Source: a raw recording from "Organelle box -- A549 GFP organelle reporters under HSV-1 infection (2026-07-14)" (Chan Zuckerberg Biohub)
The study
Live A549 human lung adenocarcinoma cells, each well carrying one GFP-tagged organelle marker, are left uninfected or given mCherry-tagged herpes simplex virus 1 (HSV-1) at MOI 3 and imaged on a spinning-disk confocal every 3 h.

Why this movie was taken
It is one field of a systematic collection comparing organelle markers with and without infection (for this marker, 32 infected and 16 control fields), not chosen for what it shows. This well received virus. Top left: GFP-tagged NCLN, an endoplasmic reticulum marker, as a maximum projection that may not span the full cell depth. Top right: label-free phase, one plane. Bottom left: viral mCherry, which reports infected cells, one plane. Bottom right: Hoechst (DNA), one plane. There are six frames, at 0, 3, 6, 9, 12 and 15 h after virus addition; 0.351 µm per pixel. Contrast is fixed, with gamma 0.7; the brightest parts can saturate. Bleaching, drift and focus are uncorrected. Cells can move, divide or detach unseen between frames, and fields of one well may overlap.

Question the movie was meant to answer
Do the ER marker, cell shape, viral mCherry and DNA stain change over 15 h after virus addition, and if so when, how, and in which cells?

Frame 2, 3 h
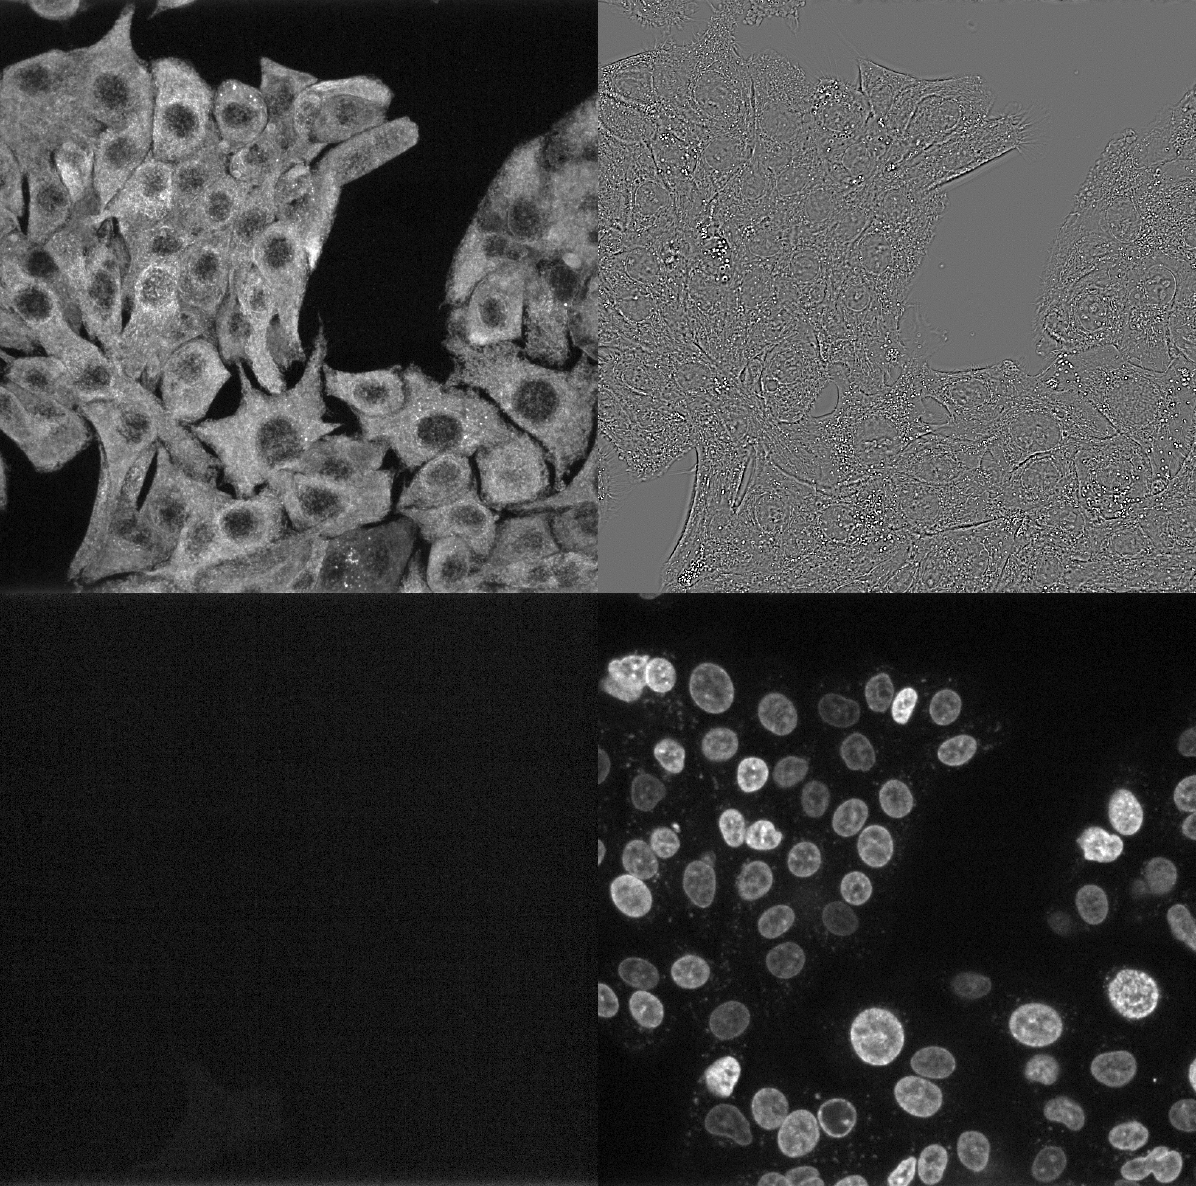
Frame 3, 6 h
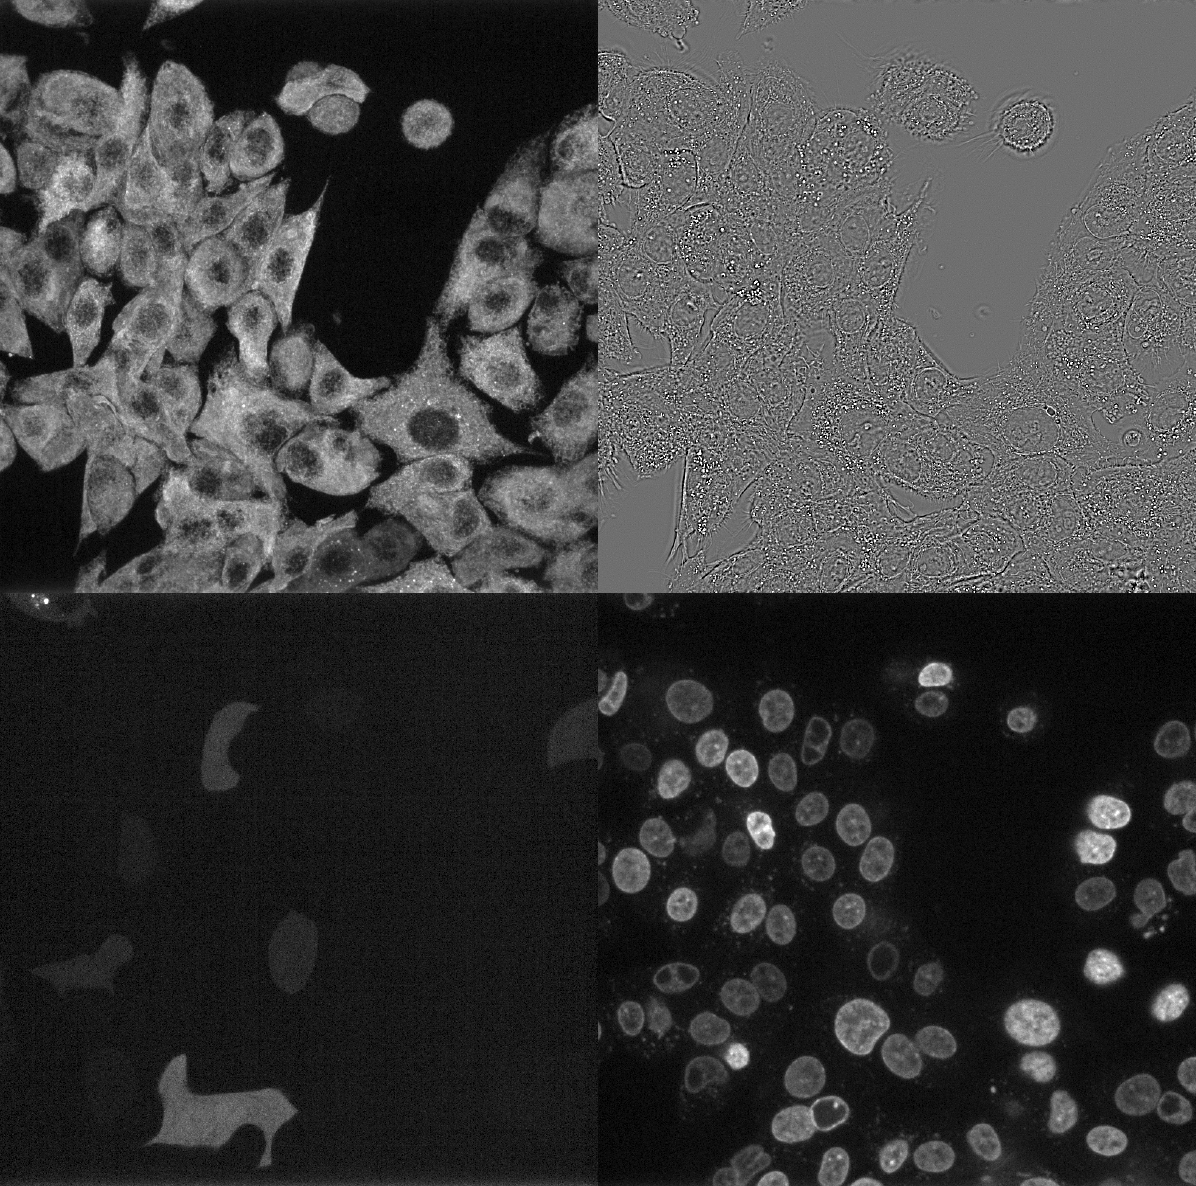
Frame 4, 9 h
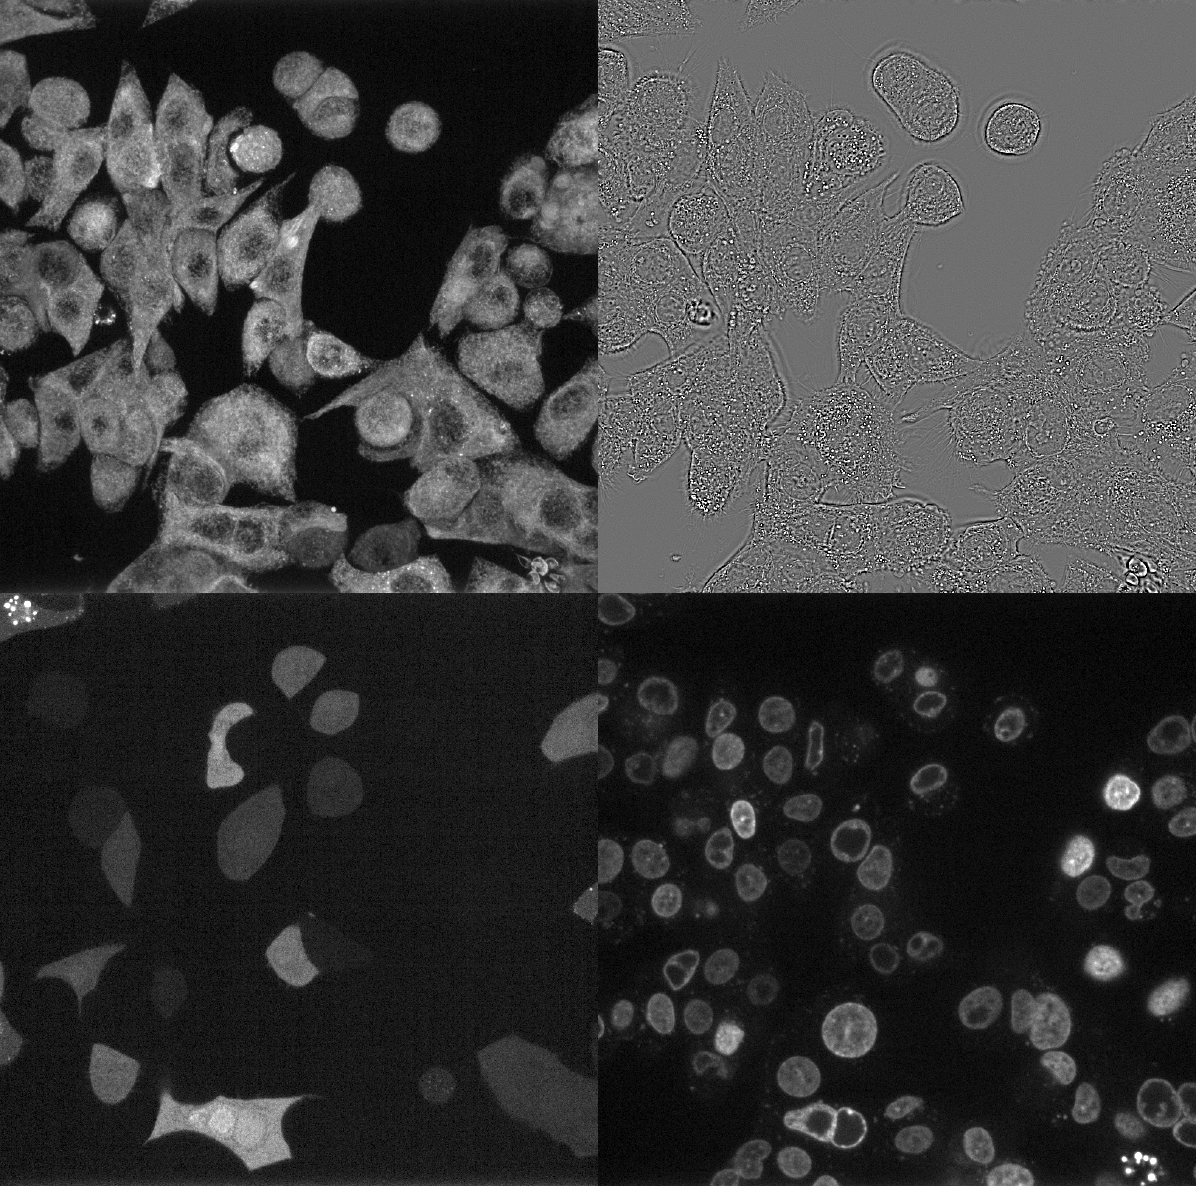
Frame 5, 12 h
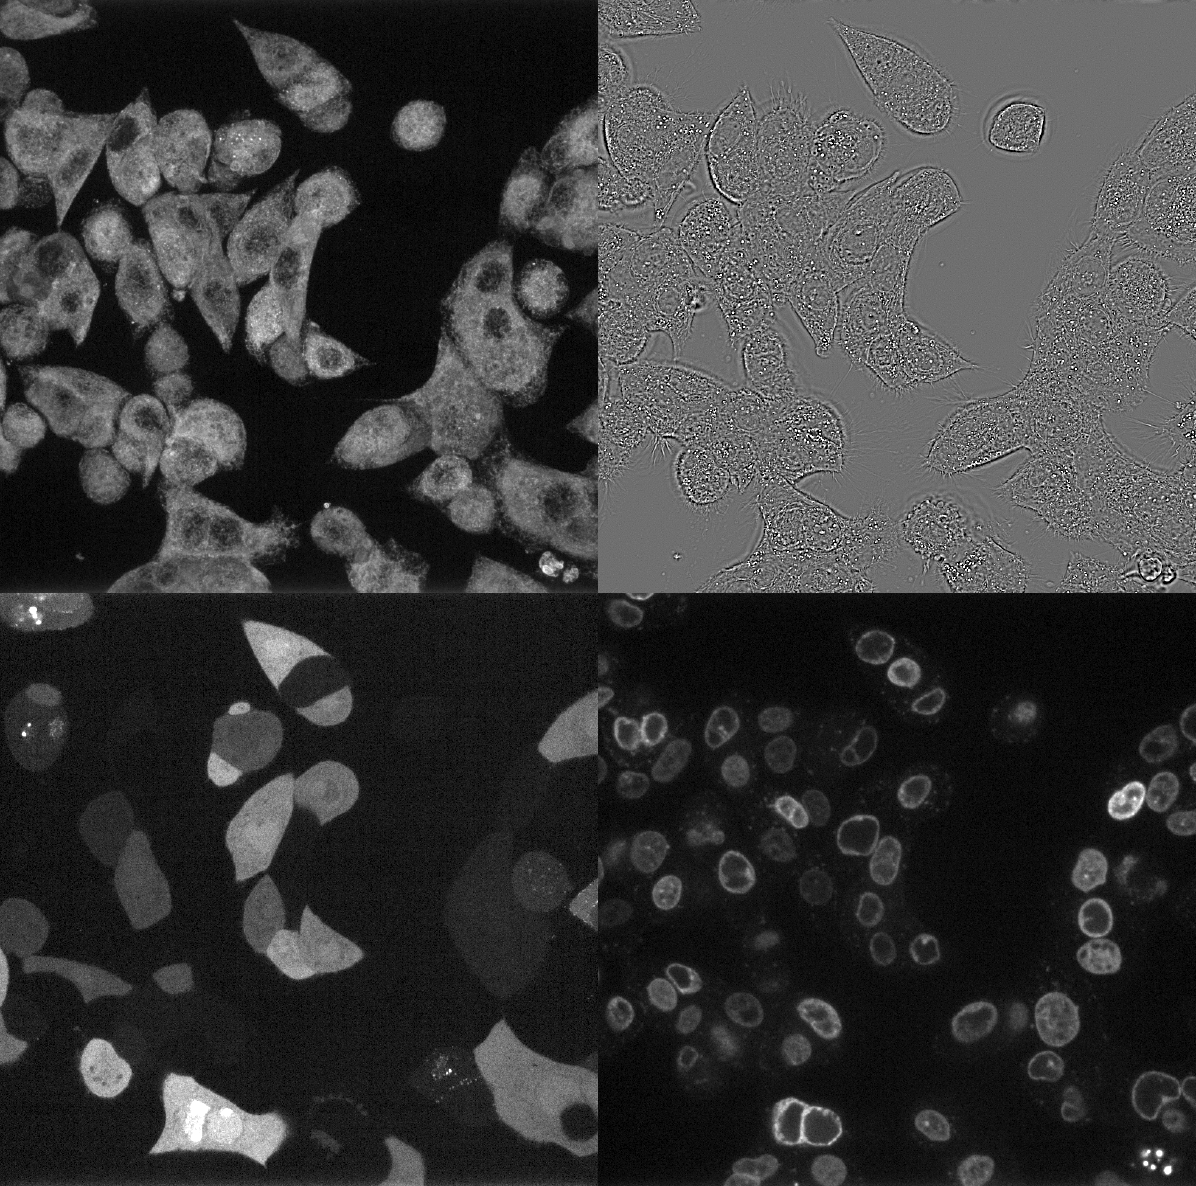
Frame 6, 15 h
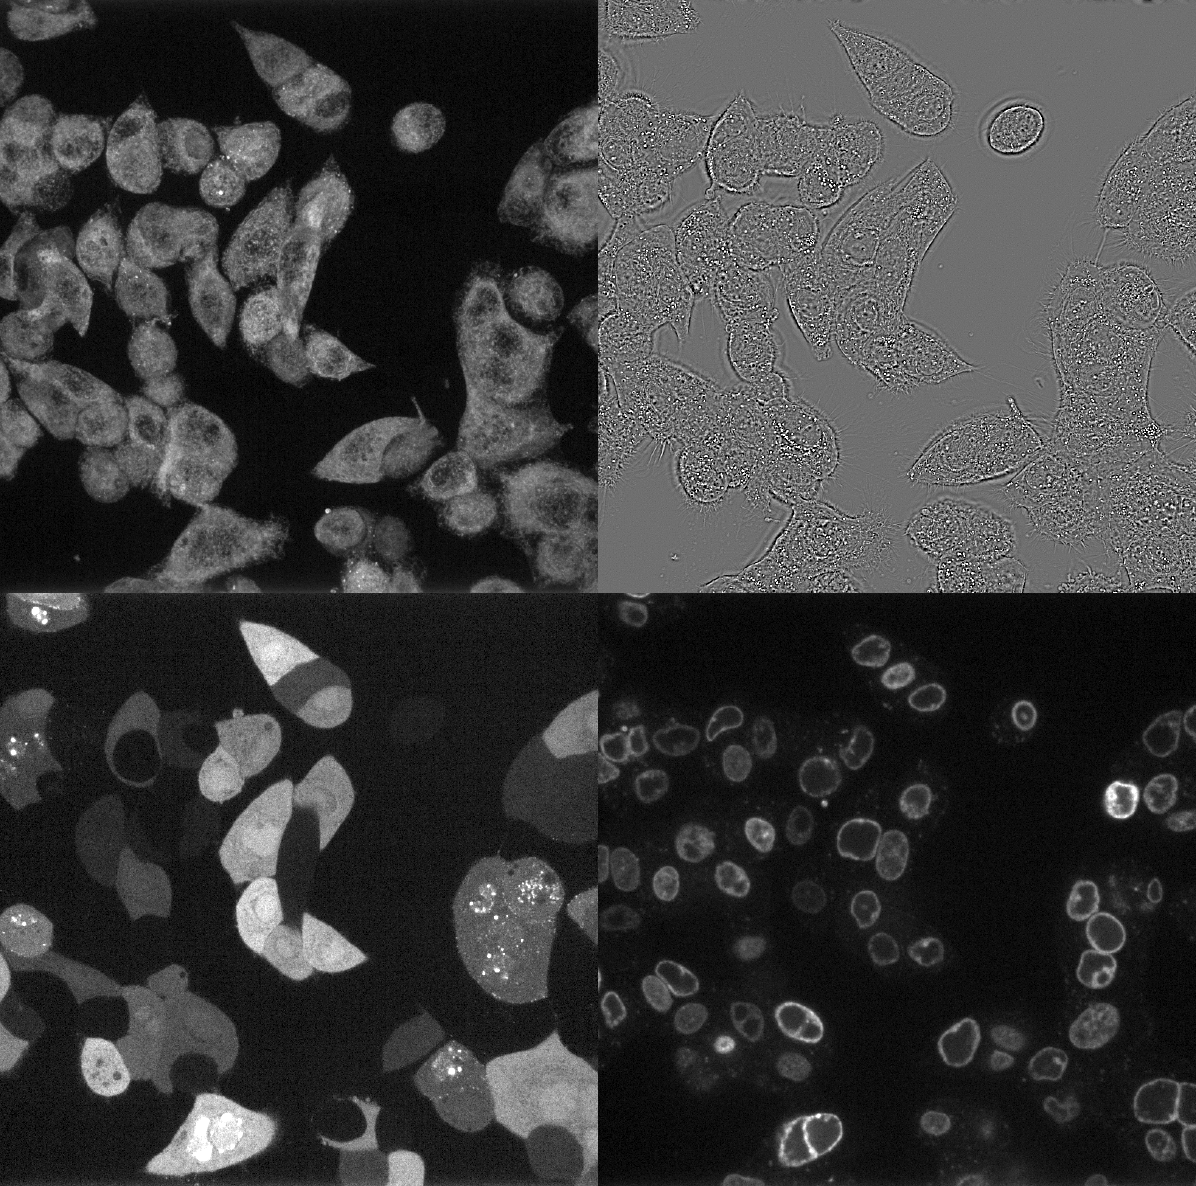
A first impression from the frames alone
Probable fusion of three infected or exposed cells, followed by convergence of nuclei that were at different stages. Seen: three mCherry-negative cells have separate NCLN outlines at 9 h. At 12 h one body has continuous NCLN, evenly faint mCherry and three nuclei, one hollow and rimmed and two still textured. At 15 h all three nuclei are rimmed or lobed and mCherry is brighter. Inference: one infected cell shared its cytoplasm with two others, whose nuclei caught up within about 3 h. Established: HSV-1 glycoproteins can fuse cells, but wild-type virus rarely makes syncytia, so this would point to a fusogenic strain, a cell-type effect or a rare event. Separately, independent infection of all three cells would give similar nuclei by 15 h.

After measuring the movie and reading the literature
Three herpes-exposed cells probably merge into one
In one event, three neighbouring lung-cancer cells with no visible viral signal 9 hours after herpes simplex virus was added had become, by 12 hours, what is probably a single fused body with three nuclei, whose appearance became more alike by 15 hours for reasons not tested.

What cannot be tested here comes first. There is no membrane marker, no z-stack, nothing between 9 and 12 h, and multinucleate bodies were not counted blind. Fusion is therefore inferred, for one event.

Seen: at the edge of the right-hand sheet, three cells have separate ER outlines at 9 h and no detectable viral mCherry. At 12 h the borders are gone and one body holds three nuclei in a row, with faint, flat mCherry (35-41 grey levels; the touching round cell reads 53-55). At 15 h mCherry is several-fold brighter and still similar around all three nuclei (89, 95, 85). The first reader's description is correct.

Inferred: fusion, about 80%. Reporter onset differs by hours between cells (PMC5671993), and distant positive cells match this closely only 7-10% of the time. The projection of the ER channel could hide a border between overlapping cells, though it resolved the borders at 9 h; mCherry is one plane, and display gamma cannot create equality between cells. Against: in D_1_10 two cells read alike at 6 h and then separate sharply at 9 h, and at 15 h the match here is looser than at 12 h.

The nuclei differed at 12 h (rim/core 0.98, 3.33, 0.82) and less at 15 h (2.05, 3.61, 1.55). Two lagging nuclei is a small number. Their change exceeds the 90th percentile of 20 comparison nuclei, but only one of the two crosses the hollow cut, which 5 of 35 low-mCherry nuclei also did. Whether sharing caused it is untested. The claim that one infected cell recruited two others is not shown: none of the three was positive beforehand.

Hoechst in the middle nucleus doubled while it fell in the other two, ending within about 10%. This suits shared contents, but it is one plane, its robustness check failed (wrong panel), and across the dataset mCherry-matched neighbours were no more equal in Hoechst than mismatched ones (p=0.29).

By eye, similar bodies appear in 2 of 3 other infected movies and once more in the main movie; in two cases, C_1_12 and the bottom of the main movie, a hollow and a textured nucleus at 6 h are both hollow later. D_1_10 holds a counter-example whose textured nucleus stays textured to 15 h. Two controls showed none but lack mCherry.

No paper accompanies the data. HSV-1 syncytia are known; the nearest opened paper is PMC5962101, in fixed Vero cells. What is left as new is the live convergence of nuclei, with its cause open.

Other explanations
1. Unfused cells overlapped or tightly apposed with matched mCherry, about 0.14. For: in D_1_10 two cells read 43-48 at 6 h as if one, then 126-139 against 94 with a sharp border at 9 h; the NCLN projection can hide borders. Against: here the match lasts over two frames of steep rise, and 9 h borders were resolved by the same projection.
2. Already multinucleate, or failed division, about 0.03 for the main body (three outlines at 9 h). Open for C_1_1 and for the binucleate body at the bottom of the main movie.
3. Spontaneous A549 fusion, about 0.03. Not seen in 2 controls, weakly tested.
4. Nuclear convergence from each nucleus's own inoculum or ordinary progression: about 0.6 for that part. Bright nuclei often dim as their cell turns positive (8 of 18 at medium and 4 of 11 at high brightness fell to 0.65 or less; two of the 4 are this body's).
5. Hoechst equality from focus or single-plane sampling: possible. Rises of 1.4-fold or more in dim nuclei: 12 of 79 control, 4 of 54 staying negative, 3 of 38 newly positive, 7 of 95 already positive. Mch-matched neighbours were not more equal in Hoechst: 25 matched pairs, median 0.45, against 75 mismatched, 0.50 log units, p=0.29; without this body 0.51 against 0.50, p=0.49.

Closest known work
Nearest opened: PMC5962101: wild-type KOS or strain 17 HSV-1 forms syncytia in Vero cells with salubrinal, and mutations in four viral genes cause fusion. Same: HSV-1 fusion by 12-18 h. Differs: fixed Vero cells, drug, no staging of nuclei.
PMC10675736 (opened): HB94 is strongly syncytial with nuclei closely gathered, HN19 shows only a small portion of membrane fusion; Vero cells, 24 h. Same: gathered nuclei. Differs: fixed, no nuclear time course.
PMC12499918 (opened): syncytial variants evolved in Vero cells; nuclei per syncytium counted. Differs: passages read give no nuclear staging.
PMC5671993 (opened): mCherry HSV-1 with Hoechst, onset differing by more than 3 h between Vero cells. Same: asynchrony. Differs: passages read do not discuss cell fusion.
PMC13556964 (opened): review of syncytial HSV-1; passages read do not describe catch-up.
PMC13011426 (opened): cell-type differences; search words hit only the reference list.
PMC5473834 (abstract only): chromatin marginalisation in HSV-1, which fits the hollow nuclei.
PMC5113006 and PMC3489897 (openings only): ABCG2 and Hoechst efflux variation; a possible reason for dim and bright neighbours.
Left as new: only a live, probable fusion in A549 with nuclei at unlike stages becoming alike; cause untested.

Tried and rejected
- mCherry in one of the three cells at 9 h, to name a donor: only background banding.
- Round neighbour as a fourth partner at 15 h (98-103 against about 90): unresolved; NCLN still shows it rounded and bordered. It also shows that matched mCherry can arise beside an apparent border.
- Hoechst equality as a general sign of fusion: came out negative.
- Screen for neighbouring pairs whose Hoechst difference collapses: 2 of 22 control, 12 of 68 infected, but several infected entries are one nucleus linked twice and it did not list this body; discarded.
- Threshold-sensitivity and reference-nucleus prints of a check read the mCherry panel by mistake; discarded. No calls were left to repeat them.
- C_1_1 left-hand body as a positive cell merging with a negative one (39 and 22 at 9 h, then mostly 91-100): the negative cell may be a neighbour that moved.
- D_1_10: hollow and textured nuclei that seem to lie in one mCherry outline stay unlike from 6 to 15 h; stacking of two cells cannot be excluded.

